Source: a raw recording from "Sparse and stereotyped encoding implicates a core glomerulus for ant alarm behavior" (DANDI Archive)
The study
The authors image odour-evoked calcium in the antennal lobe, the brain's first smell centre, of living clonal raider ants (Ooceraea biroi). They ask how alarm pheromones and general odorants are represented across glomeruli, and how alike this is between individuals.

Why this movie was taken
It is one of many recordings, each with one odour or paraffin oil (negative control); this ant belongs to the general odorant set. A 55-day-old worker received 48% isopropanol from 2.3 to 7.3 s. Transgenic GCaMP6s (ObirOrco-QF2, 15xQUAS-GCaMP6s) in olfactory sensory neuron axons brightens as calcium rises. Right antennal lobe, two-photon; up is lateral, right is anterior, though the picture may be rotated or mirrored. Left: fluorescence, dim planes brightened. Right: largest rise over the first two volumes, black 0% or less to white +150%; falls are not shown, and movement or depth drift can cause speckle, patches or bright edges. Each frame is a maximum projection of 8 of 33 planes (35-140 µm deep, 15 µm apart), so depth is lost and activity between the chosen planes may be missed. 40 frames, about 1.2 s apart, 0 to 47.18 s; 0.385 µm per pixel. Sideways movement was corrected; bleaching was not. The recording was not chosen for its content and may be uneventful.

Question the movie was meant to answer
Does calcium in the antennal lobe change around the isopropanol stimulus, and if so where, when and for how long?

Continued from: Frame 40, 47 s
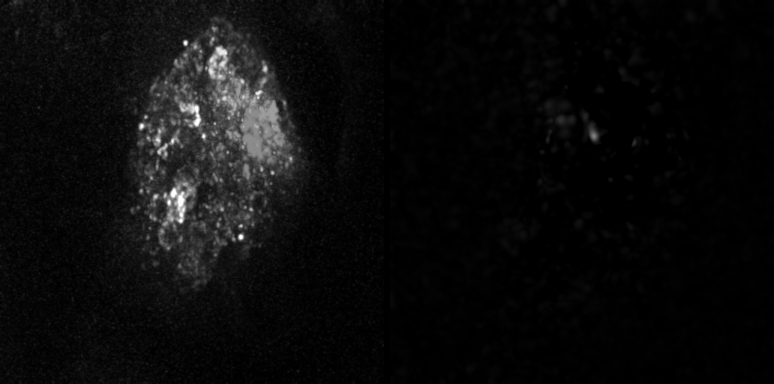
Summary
Orco-expressing olfactory neurons carry odour signals from the antenna to glomeruli. GCaMP6s in their axons reports calcium entering as they fire. The axons began at rest at 0 s. Isopropanol arrived from 2.3 to 7.3 s. Weak, scattered change appeared at 2 s, partly from movement. A cluster of terminals on the flank opposite the uniformly bright patch, near the tapered end, built from about 5 s to a peak near 8 s and had faded almost completely by 17 s. A ring of terminals below the bright patch appeared at 6 s and became the strongest signal, peaking near 8 s across probably one or two glomeruli. Its inner spot halved by about 18 s; a weak remnant lasted to roughly 34 s and had nearly gone by 35 s.

Meanwhile the lobe probably moved repeatedly between its baseline depth, intermediate positions and a displaced one, notably at 8, 23, 27 and 36 s. Another ring beside the axon loops came and went as those axons changed outline, so it was probably displacement. By 44 to 47 s the lobe was near its initial state.

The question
Yes, probably. Calcium rises in two territories: the opposite-flank cluster, perhaps a few glomeruli, from about 5 to 16 s, and the ring below the bright patch, from 6 s with a longer tail. The frames from 5 to 12 s show this best. Displaced positions at 23, 28 and 36 to 39 s recreated neither at its 8 s strength, which favours real calcium.

A second isopropanol trial in the same ant supports the cluster: terminals in the corresponding region rose from about 6 s and decayed over a similar time, with weaker arcs near the bright patch. The ant's paraffin-oil trial showed no sustained rise there, but moved abruptly near 2, 8 and 12 s, so it excludes motion only partly. In a related study, 48% isopropanol drove far weaker responses across the lobe in two-month-old ants than in two-week-old ants (PMC11265976), so a limited response at 55 days is not surprising.

The ring's duration is unclear, because depth shifts distort its tail. Responses in unsampled planes, falls in calcium, or rises within clipped areas could be missed.

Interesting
1. The candidate responses outlast the odour, and the ring outlasts the cluster. Receptors may close at different rates, or isopropanol may linger on the antenna. I am fairly sure of the early tail, less of anything after 20 s. Measuring odour at the antenna, varying pulse length and recording from sensilla would separate these.

2. The strongest rise forms a ring with a brighter inner spot. Sensory terminals may concentrate at the glomerular rim, as described in honeybees, with local differences in calcium entry. Confidence is low, because a clipped core or depth shift could hollow the centre. Finer depth sampling with an unclipped signal and a synaptic label would test it.

3. The lobe seems to alternate between similar depths, with shifts near odour onset and just after offset. The paraffin-oil trial also shifts at about 2 and 8 s, so isopropanol is not needed; the switch in airflow might provoke a movement, or muscle or gut activity may push the brain by chance. I am fairly sure of displacement, but not of its cause. A calcium-insensitive red marker, video of the head and trials with the valve timing varied would test this.

